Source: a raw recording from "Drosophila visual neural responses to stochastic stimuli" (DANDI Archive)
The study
The authors alter ion channel expression in single cell types of the Drosophila motion-detection circuit to ask how input timing sets speed tuning. T4 (light edges) and T5 (dark edges) are direction-selective; Mi4 is an inhibitory input to T4.

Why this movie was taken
Its label indicates a genetic control, with the Mi4 driver but no manipulation, for comparison with altered flies. T4 and T5 in the optic lobe of a living female express GCaMP6f (brighter when calcium rises), imaged by two-photon at 930 nm. Left: fluorescence, fixed contrast. Right: dF/F against each pixel's 25th percentile in this clip, black -44.5% to white +502%. It covers 0 to 59.69 s, the opening 780 of 12762 raw frames, four averaged per frame (about 0.31 s each, assuming 13 Hz; the header's 3 Hz is taken as an error). The session used visual stimuli, but what was shown, and when, is not stored. Scale and orientation are unknown. Stored frames appear motion-corrected; 34 raw frames were moved back, so black margins and jumps can occur. Stripes or uniform flicker are probably stray stimulus light.

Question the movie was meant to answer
When and where, if at all, does calcium change in T4 and T5 neurons of a control fly during a visual-stimulus session?

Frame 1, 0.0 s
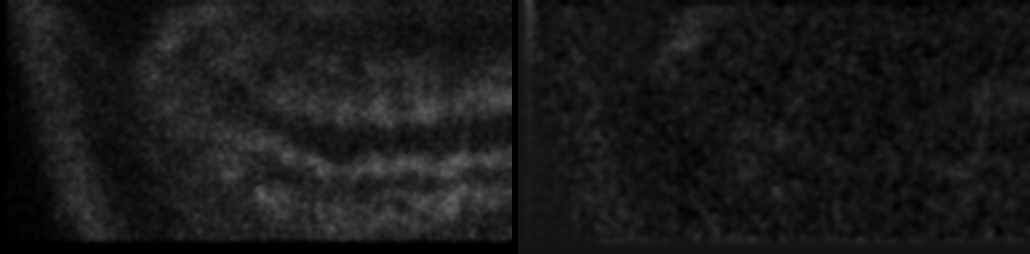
T4 and T5 neurons are the first direction-selective cells in the fly's motion pathway. From other work, T4 dendrites in the innermost medulla layer compare neighbouring points of the image for moving light edges, while T5 dendrites in the first lobula layer do so for dark edges. Both send axons to the lobula plate, where four subtypes, each tuned to one cardinal direction, end in four separate layers. Mi4 supplies delayed GABAergic inhibition to T4, helping to suppress motion in the wrong direction. Altering its channels could shift that delay and thus speed tuning; this fly, with the driver alone, should show the unaltered circuit.

GCaMP6f outlines these compartments through its resting fluorescence. The stacked, roughly parallel bands are probably layered axon terminals in the lobula plate, and the separate oblique band at the edge is probably a dendritic layer, in medulla or lobula, though orientation is unknown.

The neurons are near their calcium baseline now: dF/F is low and grainy across the layers, with only a slight elevation in the curved neuropil beside the bands. The small spots in the close-up barely exceed photon noise, so no coordinated T4/T5 response is evident, and whether a stimulus is on is unknown.

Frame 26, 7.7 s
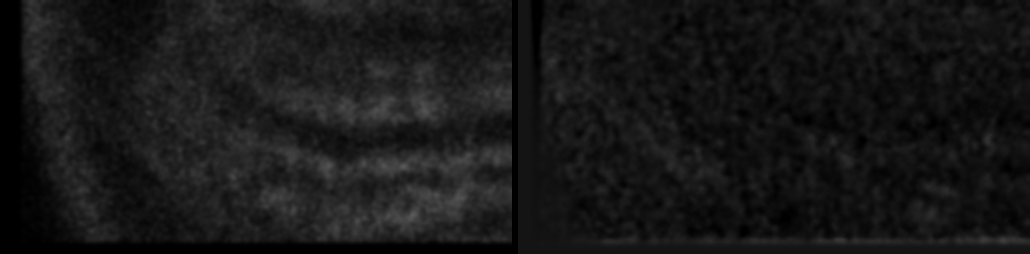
T4/T5 terminals in part of the lobula plate probably fired a brief response just after the recording began, then returned to near baseline. Calcium was already rising at 0.6 s and peaked at 0.9 to 1.2 s in the two neighbouring layers on one side of the dark gap. It was strongest in the layer away from the gap, toward one end, where fluorescence rose about 40% above its resting level in small patches. The layers across the gap changed much less. By 1.8 s most of the signal had gone, a fall quick enough for GCaMP6f after a short calcium influx.

The layers kept their positions while they brightened, and the rise was patchy, so tissue movement or uniform stray light explains it poorly. Because each layer holds terminals of one direction preference and position along it maps visual space, a local moving edge could produce this pattern, though the stimulus is unknown.

From 3.7 to 7.7 s the terminals stayed quiet apart from faint spots. The weak diagonal signal now beside the bands coincides with a sideways image shift, so it is not safe evidence of activity.

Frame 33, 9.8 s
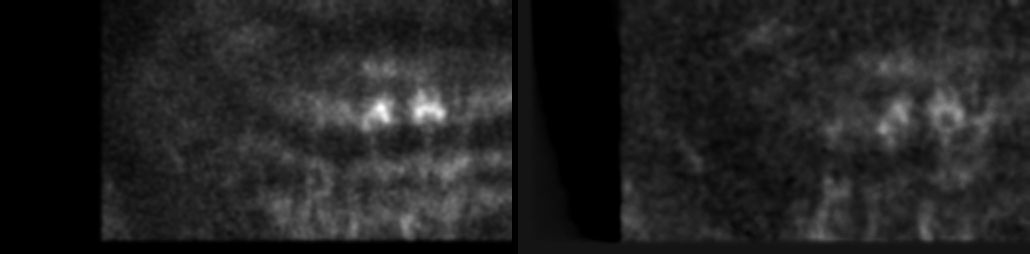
T4/T5 neurons are now producing a stronger, longer calcium response than at 1.2 s, in the layers on the opposite side of the dark gap, and it is still under way. From 8.0 s the edge neuropil and a slender diagonal process beside the layers brightened weakly; the process is probably a bundle of T4/T5 neurites. By 8.6 s the outer layer had joined in, and by 9.2 s two separate clusters of terminals next to the gap were very bright, with that layer's fluorescence nearly doubled. Both layers remain close to their peak, the outer one only slightly below its maximum at 9.5 s.

Clusters aligned across the two layers suggest that neighbouring retinotopic columns are driven together. Thin processes crossing the layers beyond the gap also brightened, probably axons. The ring-shaped cluster may be boutons around an unlabelled neurite. The faint background between structures starts to climb at about 8.3 s, probably stray light from a brightening screen. Being diffuse, it cannot create these patches, but it suggests that a stimulus began about when the terminals responded.

The rise preceded the large sideways tissue shift, which begins at 9.2 s, so motion did not start it, though a focus change may alter later shapes. The diagonal signal I doubted at 7.7 s was probably the start of real activity.

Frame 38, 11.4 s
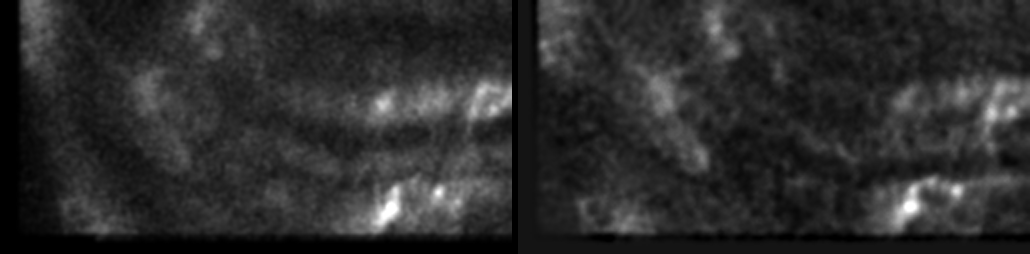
T4/T5 calcium is spreading to new groups of terminals and then to a second lobula plate layer. In the layer beside the dark gap, the two early clusters fade slowly while a neighbouring one, farther along, switches on at 10.2 s and strengthens until 11.1 s, with two bouton-like hot spots. Across the gap, a far layer lights up at 10.5 to 10.8 s in one terminal branch, then in a second beside it at 11.1 s.

This stepwise recruitment fits neighbouring retinotopic columns driven in turn by something moving across the eye. The later layer, probably tuned to another direction, may report a different part of the motion signal, though no stimulus record can confirm it. Both layers brighten before the image jumps back at 11.4 s, so the activity is probably real.

The diagonal structure is bright again at 11.1 s, while the tissue is still displaced, and a second patch of neuropil brightens near it. Its earlier signal had also faded from about 8.9 s, before most of the shift. Calcium therefore explains its return better than refocusing, although the shift at 11.4 s may change its shape. As the edge neuropil comes back into view at 11.4 s, it too is strongly active at one end.

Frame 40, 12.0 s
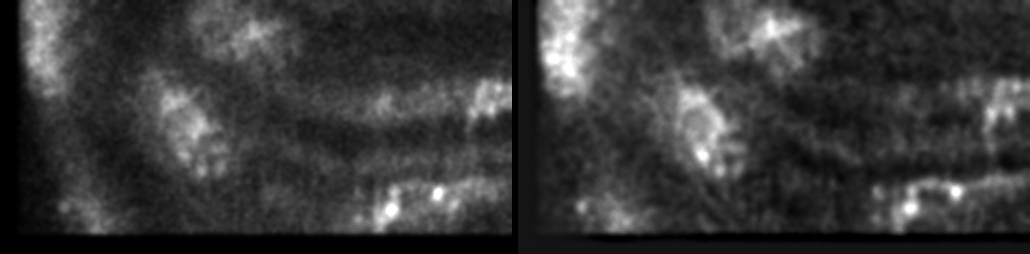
T4/T5 calcium is now rising strongly in a second territory, away from the straight lobula plate layers, while most of the earlier response there stops growing or declines. From 11.4 to 12.0 s, three separate patches brighten together: the neuropil at the tissue edge, which roughly quadruples its resting signal, the diagonal structure and a cluster near it. The last two also widen toward the layers, with new branches and bouton-like spots joining at that side, as if neighbouring columns were being recruited in turn. That would fit an edge moving across another part of the visual field, though the stimulus is unknown.

In the active layers, hot spots hold their positions as the signal around them fades, so a large tissue shift is unlikely. A local focus change could still contribute to the new shapes.

The diagonal structure now resolves into a ring with beads, so it is probably a cluster of arbors or terminals rather than the neurite bundle I proposed.

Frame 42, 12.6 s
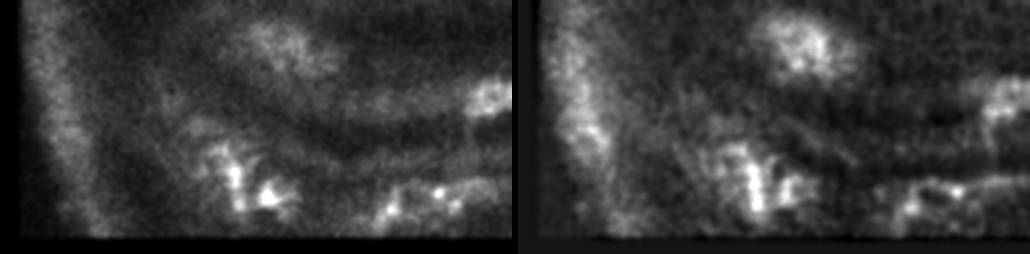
T4/T5 activity is travelling through the tissue as a wave, with three patches advancing together. From 12.0 to 12.6 s, the active zone slides along the edge neuropil, the diagonal cluster moves toward the layers, and the third patch shifts the same way beside it. Behind each, calcium falls within a few hundred milliseconds, plausible for GCaMP6f after brief input.

Different neurites are being recruited in turn: the ring fades as a rod-shaped branch and then a separate bouton-like cluster brighten ahead of it. Older hot spots in the straight layers barely move, so the small tissue shift at 12.3 s cannot explain this advance. One moving edge driving successive retinotopic columns, seen in parallel in several neuropil layers, is the likeliest cause; the edge band may be dendritic and the other two axonal.

The "diagonal structure" of earlier notes is therefore probably a stretch of curved, layered neuropil visible mainly when active, rather than a discrete bundle or cluster.

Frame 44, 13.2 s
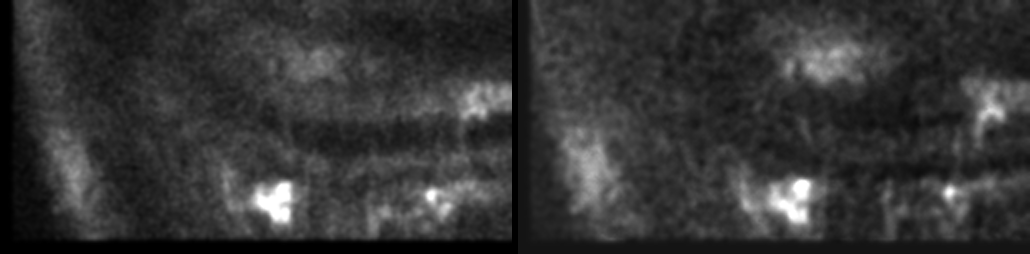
The wave of T4/T5 activity keeps advancing, but it now concentrates in one cluster of terminals while its other two fronts weaken. The rod-shaped branch loses most of its calcium between 12.6 and 13.2 s as the bouton-like cluster ahead of it fills in. Within that cluster the rise spreads again: the side nearest the rod brightens strongly by 12.9 s, and by 13.2 s the far bouton is the most intense. The tissue shifts slightly the opposite way, so movement does not explain this. Successive retinotopic columns driven by a moving edge remain the likeliest cause.

The edge neuropil and the third patch also advance by 12.9 s, then dim. Their weaker, diffuse signals may reflect finer or less strongly driven neurites, whereas the terminals load heavily with calcium.

In the straight layers, one bouton and the terminals beside the dark gap stay bright as their neighbours fade, longer than GCaMP6f decay alone would predict, so some input probably persists there.

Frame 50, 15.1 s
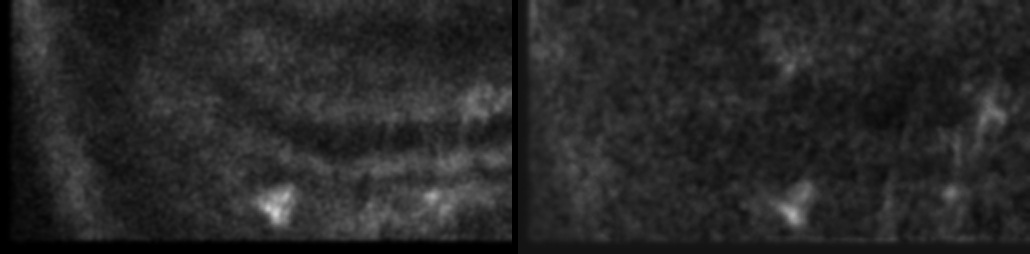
The wave of T4/T5 activity has stopped: its three fronts dim together from 13.2 s, and no new terminals light up ahead of them. The third patch has mostly faded by 13.8 s and the edge neuropil by 14.5 s. The diffuse background, probably stray stimulus light, climbed from about 8 s and levels off at about 13 s, as if a light edge had finished crossing the screen. Loss of that shared drive would explain the parallel end of the fronts. The resting layers stay clearly visible, so defocus is an unlikely cause.

The bouton-like cluster falls to less than half of its peak response by 14.2 s, its far bouton falling fastest, then stops declining: a V-shaped remnant holds about twice its resting fluorescence through 15.1 s. A plateau after a fast fall suggests continuing input, although slow calcium clearance after heavy loading remains possible. Stray light adds only a small part of it.

The terminals beside the dark gap follow a separate time course, staying bright until about 14.2 s before fading. Faint elevated signal in thin processes crossing the layers there probably marks axons.

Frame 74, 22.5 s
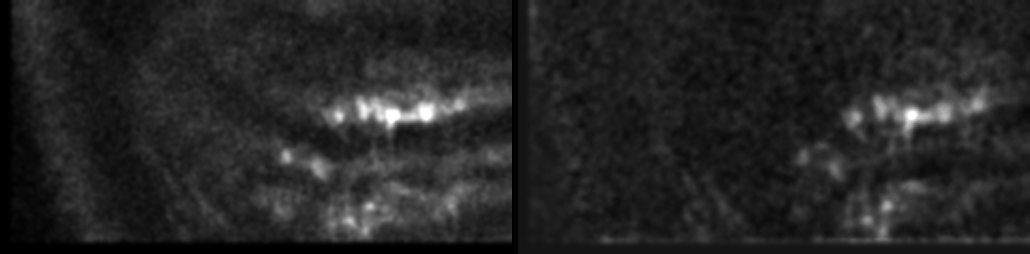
One set of T4/T5 terminals, confined to a single lobula plate layer, gave a sustained response, and a different, broader set then fired. A sharp-edged block beside the dark gap rose weakly from about 16.3 s, then jumped at 17.8 to 18.5 s and held its place and strength until about 20.3 s, more than doubling its fluorescence. Terminals farther along rose weakly during that time, and the block had nearly faded by 21.5 s. The background screen light stayed steady and no front advanced, so a passing edge is an unlikely driver; the terminals may have received tonic input or had small local motion in view. The opposite layers stayed quiet apart from the fading V-shaped cluster, as expected if they prefer other directions.

The background light then began to fall at about 21 s. From 21.8 s a thin row of boutons on the gap side of the same layer, reaching beyond the block, lit up with clusters in both layers across the gap. Several direction channels may now be driven, perhaps by a dark edge, although newly visible fine neurites allow for a focus change.

The V-shaped cluster stayed well above rest until about 18.5 s and neared baseline by 19.7 s, which favours continuing input over slow clearance.

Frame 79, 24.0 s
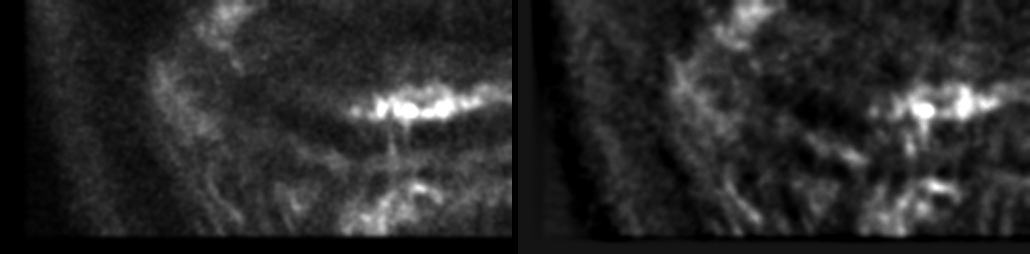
T4/T5 terminals in the layer beside the dark gap are holding a sustained calcium response, while a separate stretch of curved neuropil is newly recruited. Over 1.5 s, boutons at the row's near end dim as those in the middle and farther along stay bright or strengthen, so the active columns probably shift gradually along the layer. That duration implies continuing input. Thin processes running from the row into the gap stay elevated, probably axons. Across the gap, the small cluster nearest the curved neuropil fades by 23.1 s, but the outer layer's boutons and an arched branch strengthen, so its columns are driven on their own schedule.

The curved neuropil brightens faintly at 23.4 s, and a second patch joins by 23.7 s. This precedes the large sideways shift at 24.0 s, favouring real activity, perhaps another visual-field region being driven; however, blur at 23.7 s suggests movement had begun, and a focus change may contribute. The widespread dF/F texture at 24.0 s is mostly misalignment.

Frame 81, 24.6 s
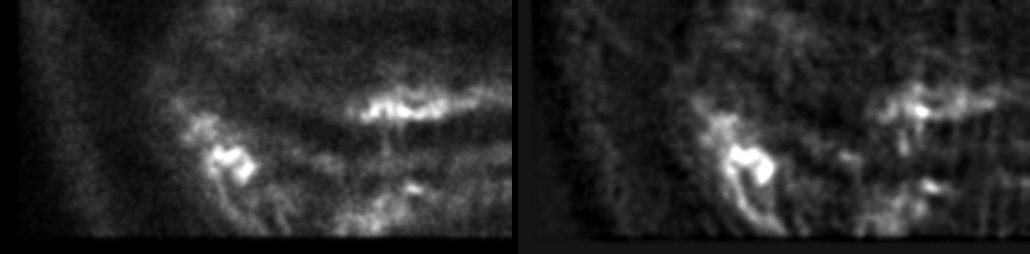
T4/T5 activity is again travelling along the curved neuropil toward the straight layers, in the same general direction as the wave near 12 s. At 24.0 s calcium is highest at the far end; by 24.3 s that patch fades as a beaded cluster lights up midway along the curve, and by 24.6 s a more intense set of bouton-like terminals ahead of it takes over. The slight tissue shift at 24.6 s is opposite to this advance, so the curved neuropil's response is probably real rather than the focus change I allowed for at 24.0 s.

Successive retinotopic columns driven by a moving edge fit best. A thin process joined to the newest terminals also brightens, probably one of their neurites filling with calcium. Unlike before, the edge neuropil shows no clear parallel front.

The row beside the dark gap and the branch across it dim without advancing, as though their drive is weakening; they are evidently on a separate schedule.

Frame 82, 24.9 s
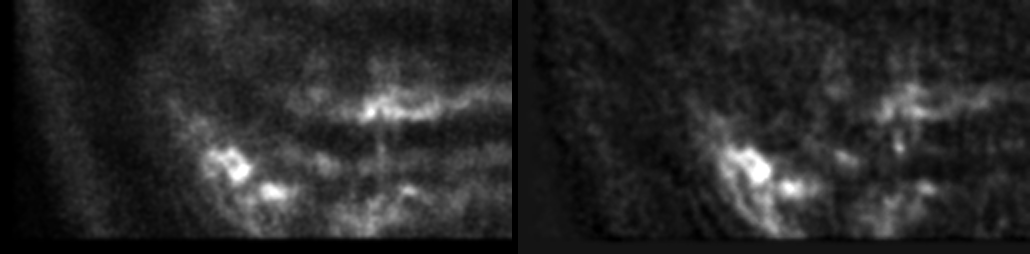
The wave of T4/T5 activity takes another step along the curved neuropil toward the straight layers, recruiting a new set of terminals ahead of the last. By 24.9 s a compact bouton-like cluster has lit up, separated from the active pair by a darker stretch. Behind it, the far patch has nearly returned to baseline and the trailing lobe of the pair is dimming, while the leading lobe stays intense. The tissue shifts slightly the opposite way, so movement does not explain the advance.

The discontinuous step suggests discrete terminals firing in sequence, probably in neighbouring retinotopic columns crossed by a moving edge, rather than calcium spreading continuously. The thin process noted earlier weakens as a second one, below the leading lobe, brightens and meets it farther down. These are probably neurites of different neurons, each following its own terminals, although a small focus change could alter their visibility.

The row beside the dark gap keeps fading in place, consistent with weakening drive.

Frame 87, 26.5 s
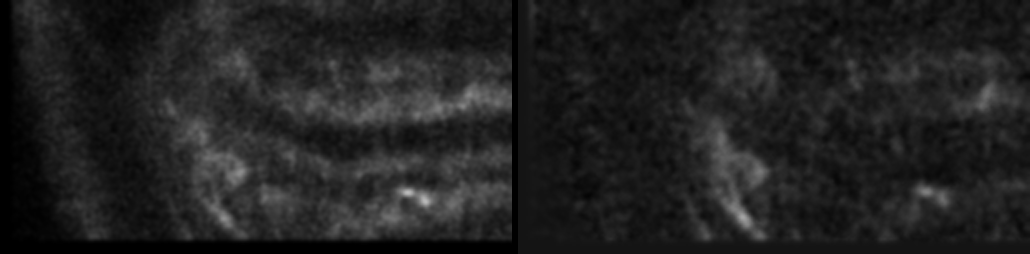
The second T4/T5 wave leaves the curved neuropil, passes briefly into terminals of the layers beyond it, and then most terminals return toward baseline. From 24.9 to 25.5 s the active pair in the curved neuropil and the compact cluster ahead of it lose most of their calcium, the trailing pair dropping first. As they fade, terminals at the near end of the row beside the dark gap rise at 25.2 s. The outer layer behind that row then brightens to a peak at 25.8 s, in column-like patches, before fading by 26.5 s. This order suggests that different direction channels were driven at slightly different times as the stimulus ended. The rest of the row dims throughout, along with the processes crossing the gap. Only one small spot farther along remains brighter at 26.5 s.

The ring in the curved neuropil keeps a moderate signal, suggesting residual input or slow clearance.

Across the gap, one bouton pair stays bright as its neighbours fade, so its input probably continues. A thin curved process below the ring also strengthens by 26.5 s, perhaps a neurite still loaded with calcium, though a slight focus change could expose it.

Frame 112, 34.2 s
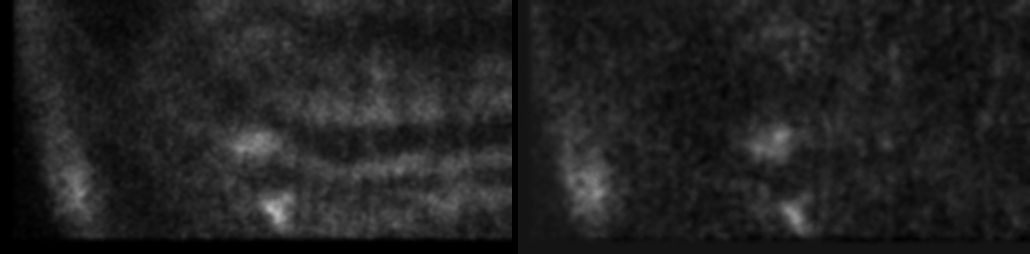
T4/T5 neurons went quiet for several seconds, and a third bout of activity has now begun in three separate patches. The ring-shaped cluster in the curved neuropil dimmed slowly, still faintly elevated at 30.2 s and near baseline by 31.7 s. That is too slow for GCaMP6f decay alone, so weak input or slow calcium clearance probably prolonged it. The curved process below it faded sooner, and the bouton pair across the gap was near baseline by 27.7 s.

At 32.3 to 32.9 s the edge neuropil brightened modestly toward one end, with weak spots in the curved neuropil, and then dimmed again, much as at 8 s. The background light starts to climb once more at about 33 s. By 34.2 s separate, stronger activity has appeared at the opposite end of the edge neuropil, and two compact terminal clusters have lit up where the curved neuropil meets the straight layers. The layers barely moved, so these are newly active terminals, not the displaced ring.

These starting places are where the wave near 12 s finished: the far end of the edge neuropil and the layer end of the curve. A second light edge may therefore be entering from the other side of the visual field, though no advance is visible yet. The straight layers show little response.

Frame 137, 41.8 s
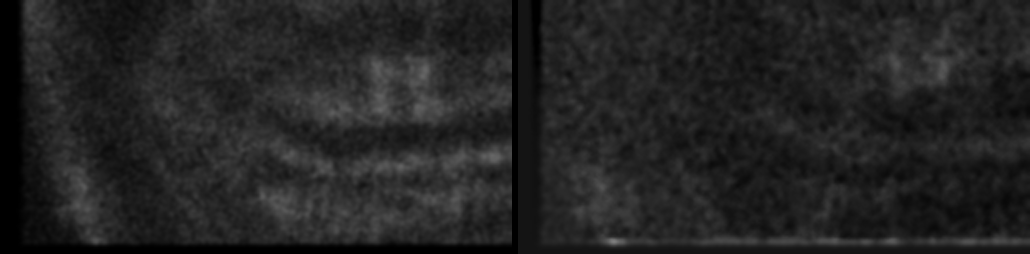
The third T4/T5 bout travelled as a wave in the reverse of the direction seen near 12 and 24 s, and sustained activity then took over in one straight lobula plate layer. In the edge neuropil the peak moves from the end lit at 34.2 s, past the middle at 34.5 s, to the opposite end at 35.1 to 35.4 s. In parallel, calcium leaves the two clusters at the junction with the layers and passes into and around the curved neuropil by 35.1 s. Successive retinotopic columns crossed by an edge moving the opposite way would fit, while the background light rises as it did during the first wave. A separate hot spot at the edge neuropil's starting end fades by about 36.6 s. The diagonal streaks joining the edge to the curve at 35.4 s may be neurites between the two, though slight refocusing could expose them.

Meanwhile, two terminal groups joined at their base light up from 34.5 s in the layer one away from the dark gap. One becomes much brighter by 36.9 s, then both fade in place, still elevated at 41.8 s. About 7 s of signal, under steady background light and with no front, implies continuing or repeated input. From 37.2 s another cluster joins in the layer between them and the gap, weakening by 40 s, so a second direction channel was probably driven briefly.

The unequal, changing brightness favours calcium over refocusing, although the pair's visible resting outline allows some focus change.

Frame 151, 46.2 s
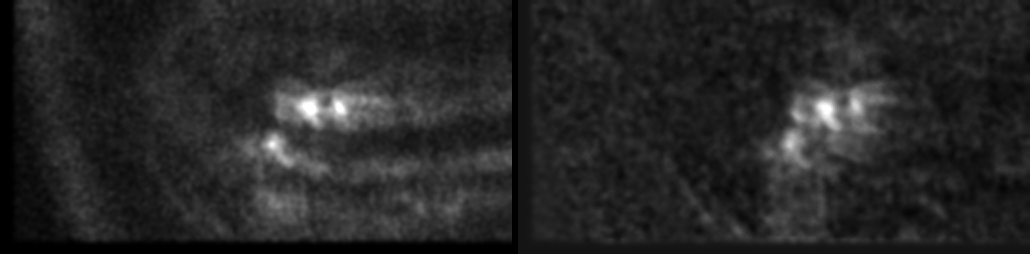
T4/T5 terminals fell quiet, then abruptly gave one of the clip's stronger responses, centred on the end of the straight lobula plate layers nearest the curved neuropil. The pair one layer from the dark gap first rebrightened modestly at 42.2 to 43.4 s, supporting the repeated input I considered at 41.8 s, and was near baseline by about 45 s. A weak rise in the edge neuropil faded over a similar period. The background light then began to fall.

At 45.5 s little was active, but at 45.8 s part of the layer beside the gap was already bright, and by 46.2 s intense bouton-like spots fill it. A cluster lights up at the end of the layer across it, with a weaker, column-like block in the outer layer beyond. Such rough alignment across three layers suggests that several direction channels serving a similar patch of visual space are driven together. Diffuse signal in the gap probably marks their axons.

The active stretch of the layer beside the gap shifts toward the curved neuropil between 45.8 and 46.2 s, although the resting layers move only slightly. This could be the start of another travelling front, driven by an edge crossing successive columns, perhaps a dark one given the falling light.

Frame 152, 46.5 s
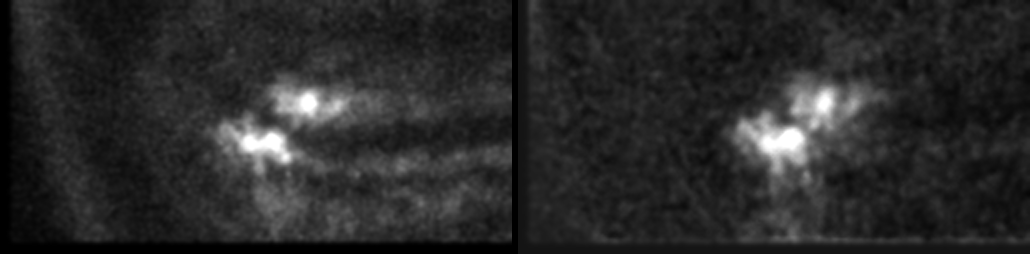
T4/T5 calcium is shifting across the dark gap while its front moves on toward the curved neuropil: the terminals at the end of the layer beyond the gap now respond most strongly, and part of the layer beside it declines. Within 0.3 s the single cluster there becomes two joined, very bright bouton-like spots, with weaker branches reaching toward the curve. In the layer beside the gap, the central bouton stays intense but the one farther along dims.

The central bouton barely moves and the tissue shift is only slight, so new terminals have probably been recruited rather than displaced. The active stretch beside the gap has moved toward the curved neuropil in each step since 45.8 s. This is the direction of the wave at 34 to 35 s and opposite to those near 12 and 24 s, so an edge moving that way across successive columns is likely. Unequal timing in the two layers may reflect their different direction tuning.

The outer layer's block becomes patchier, with short processes extending toward it from the bright cluster. These are probably neurites or neighbouring terminals, although a small focus change could alter their shapes.

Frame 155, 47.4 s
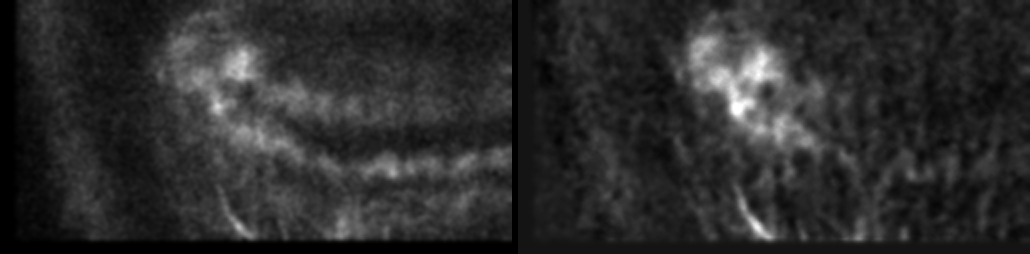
T4/T5 activity is now travelling from the ends of the straight lobula plate layers into the curved neuropil, the same direction as the wave at 34 to 35 s and the reverse of those near 12 and 24 s. The terminals across the dark gap load most heavily at 46.8 s, widening toward the curve. By 47.1 s a bouton at that leading side is among the brightest, and by 47.4 s it holds its place as those behind it lose calcium. Ahead, new clusters light up in a partial ring. In the layer beside the gap, the central bouton fades as terminals nearer the curve brighten.

Successive retinotopic columns driven by one moving edge would fit. The active path runs from both layers into the bend, so the curved neuropil is probably their continuation. The edge neuropil carries no parallel front, unlike at 34 s but as at 24 s. The background light is falling again, as it was then, which suggests a dark edge; an edge layer made of T4 dendrites would stay silent to that.

A thin curved process, probably the one seen at 26.5 s, appears abruptly as background texture rises, so a focus change may contribute, though the ordered advance began earlier.

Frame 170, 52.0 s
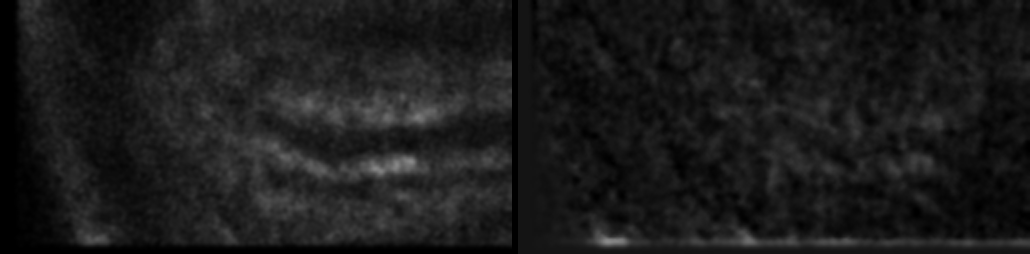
The reversed wave has ended in the curved neuropil, and activity has passed to T4/T5 terminals in the straight lobula plate layers, which then also fall quiet. By 48.0 s most of the bend has lost its calcium, leaving two bouton-like remnants that fade by 48.9 s. Meanwhile a row of terminals in one layer bordering the dark gap lights up, well away from the bend. Its far end dims first, so the active stretch shortens toward the bend by 49.8 s.

The layer across the gap then joins strongly at 49.8 s, with a weak rise in the bend, and by 50.5 s its signal is broader and dimmer, split into column-like blocks. This staggered onset suggests a second direction channel driven by a changed stimulus, though a slight focus change may contribute.

Both layers decline together through 51.1 s and are near baseline at 52.0 s, still visible at rest, so their drive probably ended. The bright spot at the image border is probably a motion-correction artefact.

